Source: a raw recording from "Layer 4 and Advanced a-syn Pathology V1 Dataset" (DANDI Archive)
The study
Alpha-synuclein preformed fibrils, which seed Lewy-like aggregates, were injected into mouse primary visual cortex (V1). Neuronal calcium was imaged in vivo to follow layer 4 activity at 3-6 months, and activity at an advanced stage of pathology in a second mouse line.

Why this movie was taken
It is one of many runs in that collection, a spontaneous activity run in live Scnn1a-Cre:GCaMP8s mouse 1149, 5 months after injection. Whether this mouse received fibrils or was a control is not stated. Two-photon imaging shows GCaMP8s, targeted mainly to layer 4 excitatory neurons; it brightens when they fire and does not label aggregates. Left: fluorescence, fixed contrast, gamma 0.8. Right: same field, dF/F above each pixel's 30th percentile in this clip, black 0% to white +92%; steady brightness is therefore removed, fine speckle is noise and embossed edges are tissue motion. The clip covers 0-59.6 s in 150 frames, 0.4 s apart, each averaging four raw frames (10 Hz; raw frames 242-841 of 3000), so fast events are blurred. Frames were rigidly aligned (shifts up to 2 px) and smoothed; bleaching was not corrected. Scale is not recorded; orientation may be rotated or mirrored. No stimulus times are given.

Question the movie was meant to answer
Which cells in this field, if any, change in calcium signal during spontaneous activity, when, how often, and are changes shared between cells?

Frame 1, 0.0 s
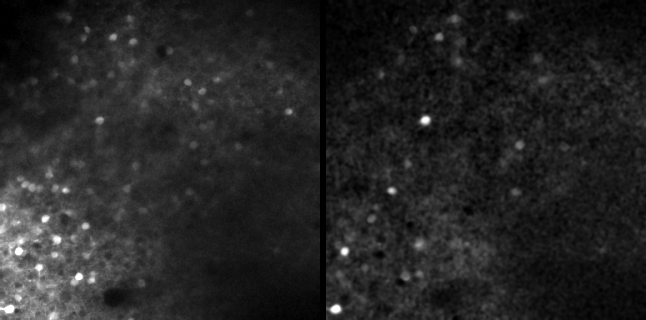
These are excitatory neurons of mouse V1, mainly layer 4 cells, which normally receive thalamic and recurrent cortical input and pass it on to other layers. When such a cell fires, calcium enters through voltage-gated channels and binds GCaMP8s, which brightens quickly and then fades as calcium is pumped out. A brighter soma therefore reports recent spiking. The run asks which cells do this without a timed stimulus, how often, and whether they do it together. Fibril-seeded pathology could alter that activity, but this animal's treatment is not given and aggregates are unlabelled.

Activity is sparse and uneven as the clip opens. Only about four somata stand far above their own low level: an isolated neuron outside the densely labelled patch, one at the patch's margin and two within it. Several others are modestly raised, while many cells bright in raw fluorescence barely register in dF/F, so their brightness is mostly steady, perhaps from high expression or resting calcium. Faintly raised neuropil in and beside the patch may reflect shared dendritic and axonal activity, or early fluorescence not yet bleached. The large dark gaps are probably blood vessels. Because the clip starts mid-recording, the active cells could be firing or already decaying; one frame cannot show synchrony.

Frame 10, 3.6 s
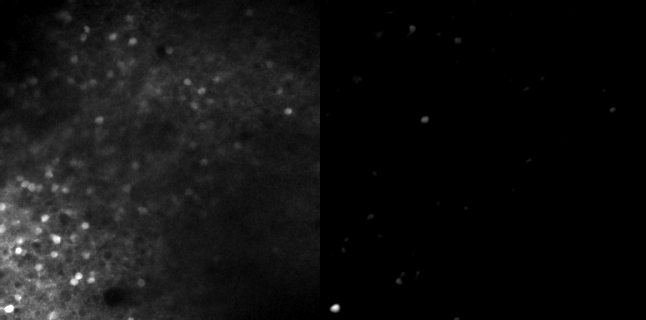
Most of the neurons active at the start are now coming down from earlier firing. The isolated neuron dims over the interval, and the margin cell and one of the two bright patch cells fall almost to their low levels, as expected when spiking slows and calcium is pumped out. The other patch cell, at the field's edge, stays bright throughout. GCaMP8s normally decays much faster than this (half-decay near 0.2 s in fly neurons, PMC10060165), so that cell probably keeps firing, though persistently high calcium is possible. The fine pattern of the inactive tissue also changes slowly, so a drifting focal plane may add to some of the fading.

The neuropil fades by 0.8 s, rises across much of the field at 1.6 s and again at 2.8 s, and falls after each. Those returns argue against my bleaching suggestion. They probably reflect brief shared activity in dendrites and axons, though a small change in focus could contribute. Most somata do not rise strongly with them, and some stay dark.

A patch neuron beside a steadily bright one jumps at 2.8 s, in the same frame as the second neuropil rise, and is fading by 3.2-3.6 s. It is among the few somata whose response coincides with that field-wide rise.

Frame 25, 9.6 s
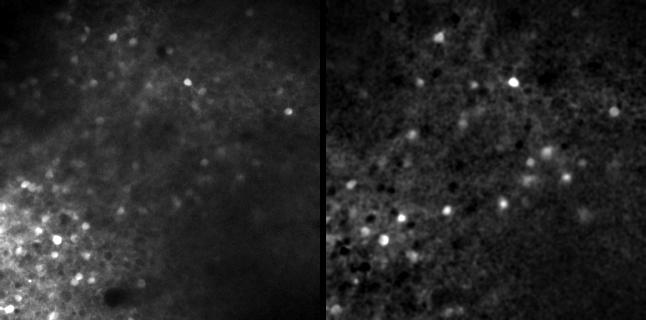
Activity passes between small groups of neurons, and then the tissue in view changes. By 4.8 s the opening isolated neuron has nearly faded; the edge patch cell is weaker and goes quiet only by about 6 s, which argues against lastingly high calcium. A second isolated neuron and about four patch cells are now bright together, then fade towards quiet by 6.4 s, probably as calcium from a brief burst is cleared.

At 6.8 s about eighteen somata across the field become visible within a single 0.4 s frame and stay up. The fine pattern of the inactive tissue between them shifts to a different, then stable pattern over the same second, and several newcomers are blurred bodies not previously seen. A lasting change in focal depth therefore probably explains most of this common onset.

Real activity rides on it. One isolated neuron outside the patch peaks near 8.4 s, and several others climb further at 9.6 s as neuropil brightens widely, perhaps through shared drive such as arousal. Most dark patch somata at 9.6 s stay near baseline while the tissue around them brightens, rather than losing calcium.

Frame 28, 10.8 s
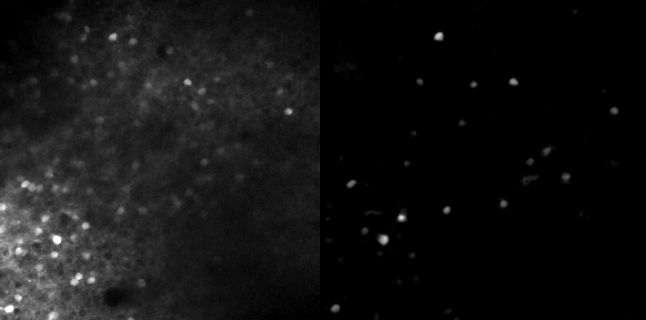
The neuropil rise ends while a subset of neurons holds its calcium. Neuropil fades stepwise from 9.6 s and by 10.8 s lies at or below its low reference almost everywhere, as would happen if a common drive stopped and dendrites and axons cleared calcium. Steadily bright somata lose about as much absolute light as the neuropil beside them, not the same fraction, so a field-wide drop in collected light is not the main cause. The vessel lumen, which contains no labelled cells, falls in proportion too, so much of this signal is glow from unresolved processes above or below the plane.

Against this fall, the upper isolated neuron brightens by 10.0 s and is still high, making continued spiking likely. Two strong patch cells and the margin cell also remain raised. The strongest riser outside the patch dims, as do several weaker cells, perhaps as their firing slows.

No large new group joins, and much the same set outlasts the neuropil rise. The pattern of inactive tissue has not changed since about 8 s, so a lasting focal shift probably keeps many of these cells, especially the blurred ones, in view.

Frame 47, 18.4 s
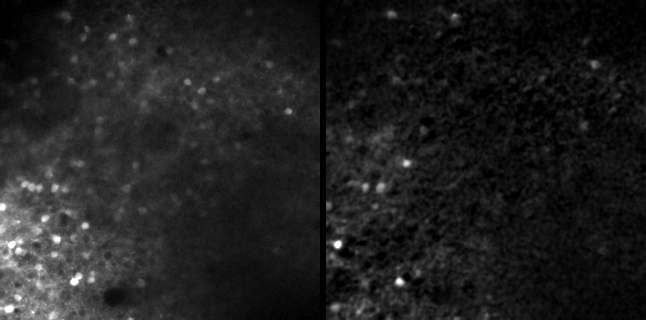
Activity passes from the lingering group to a smaller, mostly different set in and beside the patch. The earlier group stays raised to about 14 s, with neuropil partly recovered by 12.0 s, so the darkening at 10.8 s was only a dip. One isolated neuron strengthens at 12.0-13.2 s and fades by 16.0 s, suggesting its own burst. Most others decline together from 13.6 to 14.8 s, just as the pattern of inactive tissue leaves the state it had held, so a focal shift probably removes many of them from view.

The new cells rise in a staggered order. A row of margin and patch cells brightens at 15.2-16.0 s, a neuron just outside the patch peaks near 17 s, and a lower patch cell is bright by 17.2 s. An edge cell is bright at 16.0 s, dim at 17.2 s and bright again at 18.4 s, probably from two bursts. Such different timing excludes one single step of focus, but the tissue pattern keeps changing from 14 to 18 s, and a drifting plane could also bring cells into view one after another. The strongest, several times their low level, are the best candidates for individual firing.

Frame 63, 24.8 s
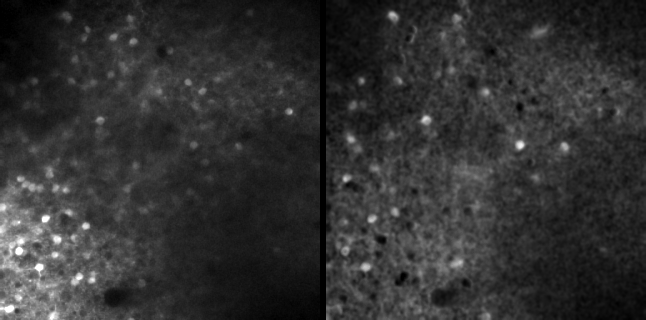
The network falls to a quiet point and then enters a second widespread rise. The staggered cells wind down first: the neuron just outside the patch and the lower patch cell are fading by 19.6 s, while the edge cell stays bright to 20.0 s and drops by 20.4 s. A margin cell holds its calcium longest, fading only after 20.4 s. Neuropil darkens almost uniformly at 20.4 s; steadily bright somata lose no more absolute light than the tissue beside them, so the loss is mainly of a diffuse signal rather than of collected light.

One isolated neuron is clearly up by 21.6 s, before the neuropil, and stays bright to 24.8 s, so it is probably firing repeatedly. Another is bright at 22.8-23.6 s and then fades. A lower patch neuron, dark until 22.4 s, climbs steadily to 24.8 s, when further isolated and patch somata join as neuropil climbs. The vessel lumen rises by about the same fraction, roughly a fifth to a quarter, so the shared signal includes glow from processes outside the plane and is not only local dendrites and axons. Fine processes and a ring-like soma also appear as the tissue pattern drifts, so changing focus probably accounts for some recruits.

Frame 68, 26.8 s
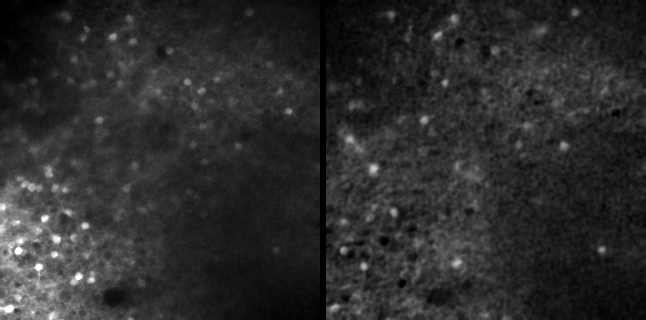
The second widespread rise dips and returns in full, while individual neurons follow separate time courses. Neuropil drops across most of the field by 25.6 s, recovers through 26.0 s and by 26.4 s is as high as at 24.8 s, before easing again at 26.8 s. Shared dendritic and axonal activity probably waxed and waned within two seconds, much of it in unresolved processes.

One of the two brightest isolated neurons fades from 25.2 s, as expected when firing slows and calcium is cleared. The other stays strong through that dip until 26.4 s, then falls by 26.8 s, so it probably kept firing longer. A third changes little. Two patch cells also fade by 25.6-26.0 s, while a cell just above the patch rises then and is highest at 26.8 s. The lower patch neuron that climbed before 24.8 s stays raised, and a process shows below its soma at 26.0-26.4 s.

A neuron in the sparsely labelled tissue brightens at 26.4-26.8 s without obvious motion edges, making it a plausible late recruit. Patch cells with paired bright and dark rims are less convincing: tissue displacement probably contributes.

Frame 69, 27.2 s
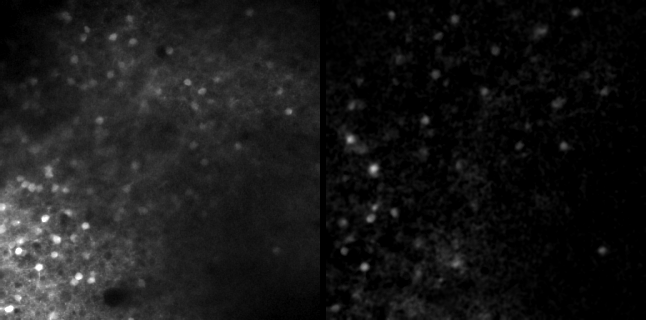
The shared component of the second widespread rise drops away abruptly, leaving individual active neurons exposed. Neuropil falls to near its low reference within 0.4 s, with a faint residue in and beside the lower patch. Shared dendritic and axonal firing may have stopped. The sparsely labelled tissue darkens just as suddenly, but steadily bright somata do not lose light in proportion to their brightness, so a field-wide loss of collected light can explain only a minor part.

Against that fall, the cell just above the patch and a neighbour at the field's edge remain strongest, so their calcium is probably still high from recent or continuing spikes. The lower patch neuron also stays raised. The late recruit in the sparse tissue persists, though at about half its earlier level, which supports a real response.

In the isolated population, one soma bright at 26.8 s nearly vanishes while two nearby, previously faint somata become clearer. This could be a handover in firing, but several newly clear cells look blurred, so a focus shift remains possible.

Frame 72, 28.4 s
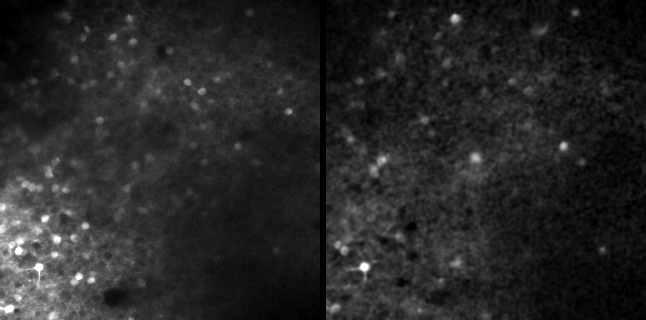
The shared signal returns, and a few neurons fire against it. Neuropil stays low at 27.6 s, then climbs through 28.0 and 28.4 s, so the fall at 27.2 s now looks like a dip of about a second rather than a clear end to the widespread rise. Dendrites and axons may be active together again; the sparse tissue brightens too, as expected if part of the signal comes from unresolved processes.

The lower patch neuron, already raised since about 24.4 s, holds near that level at 27.6-28.0 s and surges at 28.4 s, when its soma and several proximal processes light up within one frame. Back-propagating spikes during a burst could load those dendrites with calcium. The processes also come and go, so a small focus shift may help expose them, although nearby steadily bright somata keep their light.

Elsewhere, one isolated neuron rises by 28.0 s. Another, and a cell in the sparse tissue beyond the patch, jump at 28.4 s, probably as separate burst responses. The cell just above the patch and its edge neighbour fade as a soma touching the former appears.

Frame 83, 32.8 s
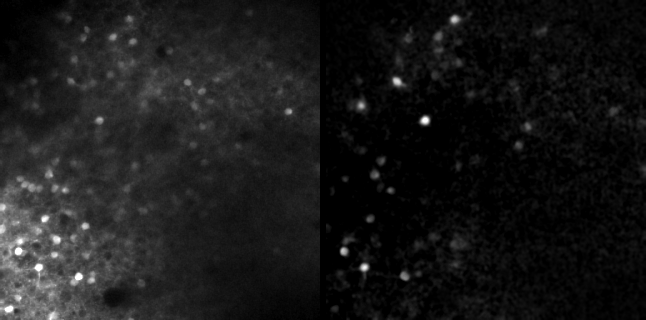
The shared signal breaks up and neurons fire in a staggered sequence. Neuropil drops by 29.2 s, partly returns at 30.0-31.2 s, then falls to its low reference across most labelled tissue by 32.8 s, probably as common dendritic and axonal activity wanes. Less collected light may deepen that fall.

An isolated neuron above the patch jumps by 29.2 s, while neuropil is low, and stays bright to 32.8 s. Its soma also brightens in place in raw fluorescence, so sustained firing is likely. A top neuron dims at 29.2 s, then surges by 30.0 s with a close neighbour, perhaps through shared input. The neighbour fades first. A margin cell peaks at 30.0 s and is nearly quiet by 32.8 s, when two other isolated neurons and a lower patch cell stand out.

The patch neuron with visible processes keeps its calcium throughout, dimming slightly, which suggests repeated spikes rather than one burst. Faint, blurred patch somata remain uncertain because focus may still vary.

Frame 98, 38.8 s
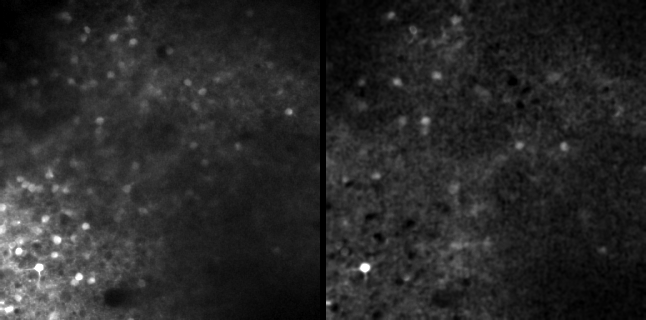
Activity hands over among the isolated neurons, then one patch neuron fires strongly again. The neuron above the patch fades gradually from its sustained response. Meanwhile a neuron farther into the sparse tissue rises at 33.6 s, peaks near 34.8 s and then decays. By 34.8 s an upper neuron surges, and two weaker neighbours rise with it from about 34.0 s, so all three are raised together for over a second, perhaps through shared input. They outlast the field-wide dip at 36.0 s, so their calcium does not simply follow the neuropil. A top neuron peaks briefly at 37.6 s, probably a separate burst.

The patch neuron with visible processes dims to 36.0 s, then surges by 37.6 s as several dendrites light up, and its soma stays very bright at 38.8 s. This recurrence, also visible in raw fluorescence, strengthens the case for repeated bursts loading its dendrites.

By 38.8 s neuropil rises widely, perhaps a third shared rise. Nearly all patch somata brighten with it, the steadily bright ones by a smaller fraction, so they look dark only by contrast. That fits a diffuse signal from many processes, and the sparse tissue's brightening suggests some lies outside the plane.

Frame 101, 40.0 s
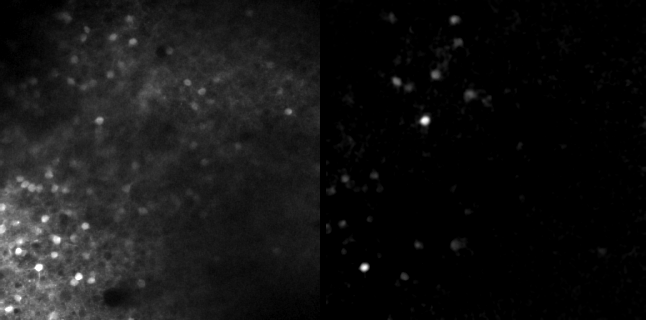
The third widespread rise collapses, but two neurons keep strong calcium signals. Neuropil is still high at 39.2 s, especially on the patch side, drops sharply by 39.6 s and is at or below its low reference almost everywhere by 40.0 s. Shared dendritic and axonal firing probably waned. The sparse tissue darkens too, but steadily bright somata lose only about the same absolute light as the neuropil beside them, so the fall is of a diffuse signal rather than of collected light.

Against this fall, an isolated neuron well above the patch surges at 39.6 s and stays bright. Its soma also brightens in raw fluorescence, making a new burst likely. The patch neuron's soma eases only slightly while its processes fade, perhaps because thin dendrites clear calcium faster; a focus shift could also hide them.

Two neurons in the sparse tissue fade with the neuropil. Two diffuse signals at the lower patch margin, brightest around 39.2 s, resolve into weak somata by 40.0 s, so changing focus probably explains part of their appearance.

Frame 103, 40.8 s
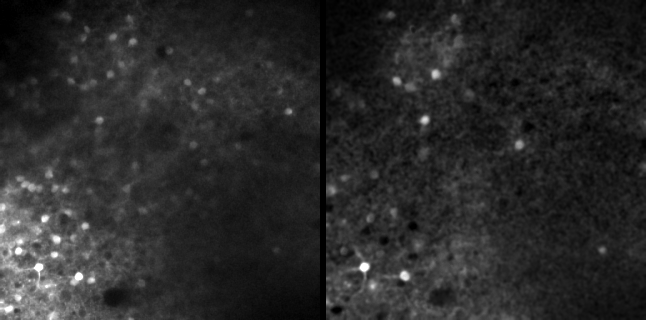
The shared rise resumes within a second while a second patch neuron joins the bursting one, so the fall at 40.0 s was another brief dip. Neuropil recovers through 40.4 s and is raised widely by 40.8 s. Dendrites and axons may be active together again. Nearly all patch somata brighten too, the steadily bright ones by a smaller fraction, and the sparse tissue brightens, as a diffuse signal from many unresolved processes would produce.

The patch neuron's soma recovers to its earlier brightness as its dendrites reappear, and they gain more than the neuropil around them. A fresh burst reloading the dendrites is plausible, although a slight focus shift could also hide and reveal them. Its neighbour brightens stepwise and shows a process by 40.8 s, probably as its own firing loads a dendrite.

The isolated neuron above the patch eases slightly, and an upper neuron strengthens by 40.4 s and persists. A sparse-tissue neuron, faint at 40.4 s, jumps at 40.8 s and also brightens in raw fluorescence, making a new burst likely. Timing thus overlaps without being uniform.

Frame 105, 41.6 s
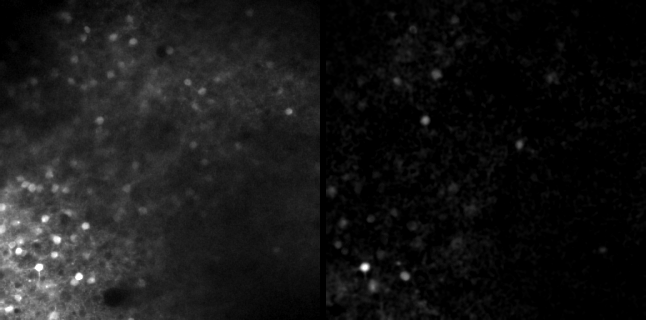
The shared rise drops away again while the two bursting patch neurons separate. Neuropil dims by 41.2 s and lies at or below its low reference almost everywhere by 41.6 s. Patch somata dim with it almost without exception, by a similar fraction, so nothing here singles out a returning focal plane. Waning activity in dendrites and axons is a plausible cause, but so general a fall cannot by itself exclude some loss of collected light.

The first patch neuron's soma stays very bright, so it probably keeps firing, although its dendrites shrink to short stubs. Its neighbour dims stepwise and loses its process by 41.2 s, as expected if its burst is ending. The isolated neuron above the patch and the upper neuron also fade. The recent sparse-tissue riser dims by 41.2 s but remains visible, suggesting a brief burst. One steadily labelled patch soma rises slightly against the trend, too small a change to call firing. No clear new recruit joins.

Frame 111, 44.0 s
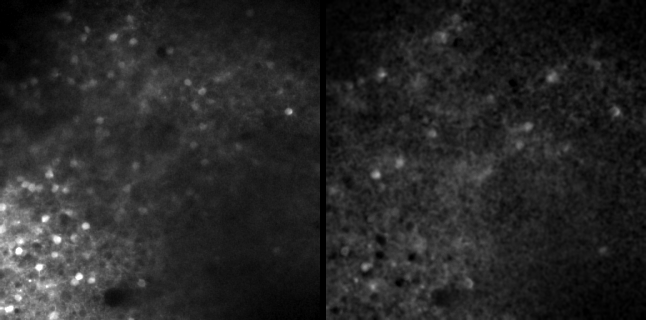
The patch neuron that dominated the last few seconds ends its firing episode, and activity passes to cells around the patch margin. Its soma stays bright to 42.0 s, then dims stepwise to a weak signal by 43.2-44.0 s, as expected if spiking stops and calcium is cleared. The isolated neuron above the patch also fades gradually.

New rises are staggered. At 42.0 s a neuron just above the patch, an upper patch cell and an edge patch cell brighten together, perhaps through shared input; the edge cell fades first. A sparse-tissue neuron peaks by 42.4 s and then decays. A margin cell appears at 42.4 s and peaks at 43.6 s, when neuropil is still low. It also brightens in raw fluorescence, so its own burst is likely.

Neuropil briefly recovers at 42.0 s, nearly vanishes by 42.8-43.2 s, then jumps widely at 44.0 s. Nearly all patch somata rise with this jump, though the steadily bright ones gain a smaller fraction and so look dark against it. A shared increase in dendritic and axonal calcium fits, probably including processes outside the plane; some newly visible somata remain uncertain.

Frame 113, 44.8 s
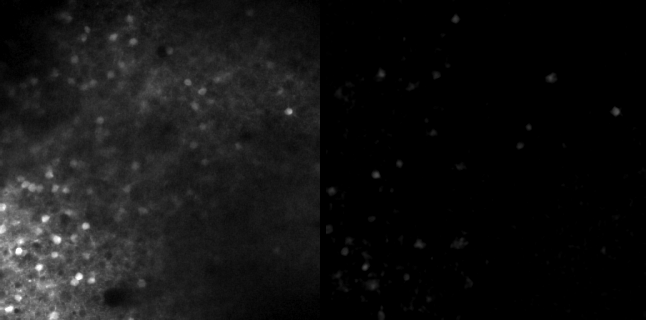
The shared rise lasts under a second, and only scattered neurons keep raised calcium as it goes. Neuropil is already falling at 44.4 s and lies at or below its low reference almost everywhere by 44.8 s. The loss is uneven: the upper sparse tissue darkens first, while the patch side lingers. Common dendritic and axonal activity probably waned. Steadily bright somata do not dim in proportion to their brightness, so a loss of collected light is at most a minor part.

Against this fall, a top neuron brightens clearly at 44.4 s and is dimmer but still visible at 44.8 s, making a brief burst plausible. A far isolated neuron in the sparse tissue also strengthens by 44.4 s and falls to about half by 44.8 s. The margin cell from 43.6 s declines over about a second, consistent with calcium clearance or sparse continued spikes, and its neighbour fades faster.

Two diffuse somata at the lower patch margin become distinct at 44.4 s and then weaken. They resemble the signals at 39-40 s, so focus remains a likely contributor.

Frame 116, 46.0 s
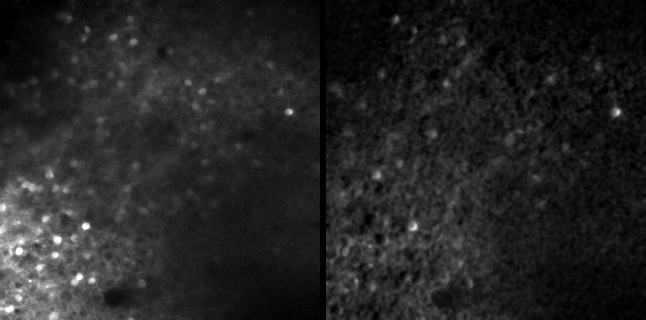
The network passes through about a second of near-silence, then enters another shared rise with a few stronger cells standing out. At 45.2 s neuropil and most somata are at or below their low references, and the top neuron and several isolated cells are fading, as expected when firing stops. A patch soma with a short process appears then, but is lost by 45.6 s, too briefly to call a burst.

Neuropil returns patchily at 45.6 s, more on the patch side, and widely at 46.0 s. Dendrites and axons may be firing together, and patch somata brighten with them. At the same time the tissue slips slightly sideways, which gives many somata crescent edges, so weak rim-like signals from here on are not evidence of firing.

One patch neuron jumps at 46.0 s with a thin process above it. Its total light rises well beyond what a sideways slip would give, making a new burst likely despite its uneven rim. The far sparse-tissue neuron dims and rebounds with the background, though its final signal is much stronger, so renewed firing is plausible. The margin cell also rebounds, less convincingly.

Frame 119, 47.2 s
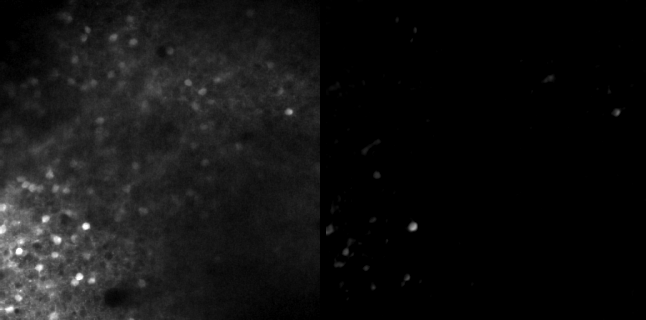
The shared rise that began at 45.6 s collapses within about a second, leaving a few neurons with high calcium. Neuropil dims stepwise from 46.4 s, and by 47.2 s nearly everything lies at or below its low reference. Common dendritic and axonal firing probably waned, and almost all patch somata dim with it. Only two or three brighten slightly by 46.8 s, so there is little sign of a returning focal plane. The final darkening may include less collected light, because here bright somata lose rather more than the tissue beside them.

The patch neuron peaks at 46.4 s and dims only slowly. Its soma fills out from an uneven rim to a nearly complete disc, which strengthens the case for a real burst. Its process fades from 46.4 s, through calcium clearance or changing focus.

The far sparse-tissue neuron outlasts the neuropil while fading, suggesting slow clearance or some continued firing. The margin cell weakens, and the top neuron nearly vanishes by 46.4 s. A faint process-like segment at 47.2 s is too brief to interpret.

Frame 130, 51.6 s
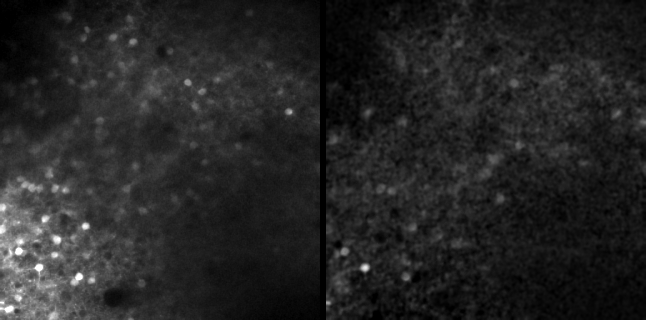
Activity passes from the margin of the patch to a new, loosely clustered group, within which one patch neuron fires strongly. The patch neuron from 46 s dims slowly and is faint by 50.8 s, as its calcium clears, and the far sparse-tissue neuron has largely faded by 48.8 s.

An upper neuron appears at 48.8 s and surges by 49.6 s with several isolated cells above the patch, perhaps through shared input. A lower patch neuron brightens then too, with processes radiating from its soma; it is the earlier repeat burster. Its soma stays bright to 51.6 s, so repeated spiking is likely. A sparse-tissue neuron peaks later, at 50.0 s, and outlasts the dip at 50.8 s.

Neuropil rises mainly beyond the patch at 49.6-50.0 s, lingers instead on the patch side at 50.8 s, then rises almost everywhere by 51.6 s. Local dendritic and axonal activity could differ this way. Edges at 50.0 s show that the tissue is still displaced there, but at 51.6 s nearly all patch somata rise slightly with the neuropil, so that later rise needs no focus shift.

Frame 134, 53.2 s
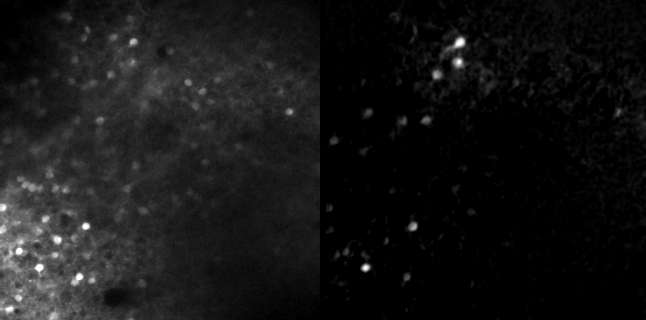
A cluster of three upper neurons fires together just as the latest shared rise collapses. Neuropil peaks almost everywhere at 52.0 s, then drops sharply by 52.4 s. It partly returns around the cluster at 52.8 s, while falling to its low reference across most of the patch side. The three somata appear at 52.8 s and surge by 53.2 s, also brightening in raw fluorescence, so near-synchronous bursts are likely. The same three were raised together at 34.0-35.2 s, which strengthens the case for shared input. The surrounding neuropil could include their own dendrites and axons. Patch somata rise and fall with the wider neuropil signal, almost without exception, as a diffuse signal overlying them would produce.

Other neurons follow different schedules. An isolated cell above the patch jumps at 52.0 s and fades by 52.8 s, when a neighbour appears and the patch neuron from 46 s surges again. The repeat burster strengthens at 52.0 s, with processes visible, and its soma stays very bright as they disappear. Its spiking probably continues, although focus may hide its dendrites.

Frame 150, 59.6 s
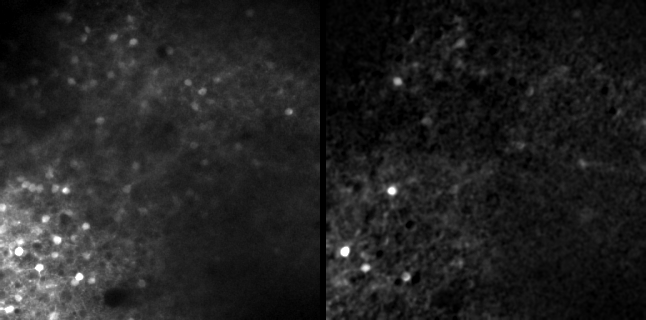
The upper trio's shared burst ends, a small group fires together after a quiet spell, and two patch-side neurons surge as a new shared rise begins. The trio dims together by 54.4 s and is faint by 55.2 s, as calcium clears. The patch neuron from 46 s declines more slowly. The repeat burster fades to 56.4 s.

At 56.8-57.2 s, with a brief neuropil rise, the burster, two isolated neurons above the patch and one member of the trio brighten within a frame or two, a second member weakly. The tissue is displaced sideways then, but the cells' total light also rises, so shared firing is likely. By 57.6 s neuropil is low again and most are fading, which suggests a short common event rather than sustained firing.

At 59.6 s neuropil is raised widely, most around the patch, and a patch and a margin soma surge, also brightening in raw fluorescence; the patch cell was already modestly up at 58.4 s. Nearly all patch somata rise with the neuropil, the steadily bright ones by a smaller fraction. Across the clip, individual cells fire intermittently, sometimes in small groups; network-wide synchrony remains unproven.

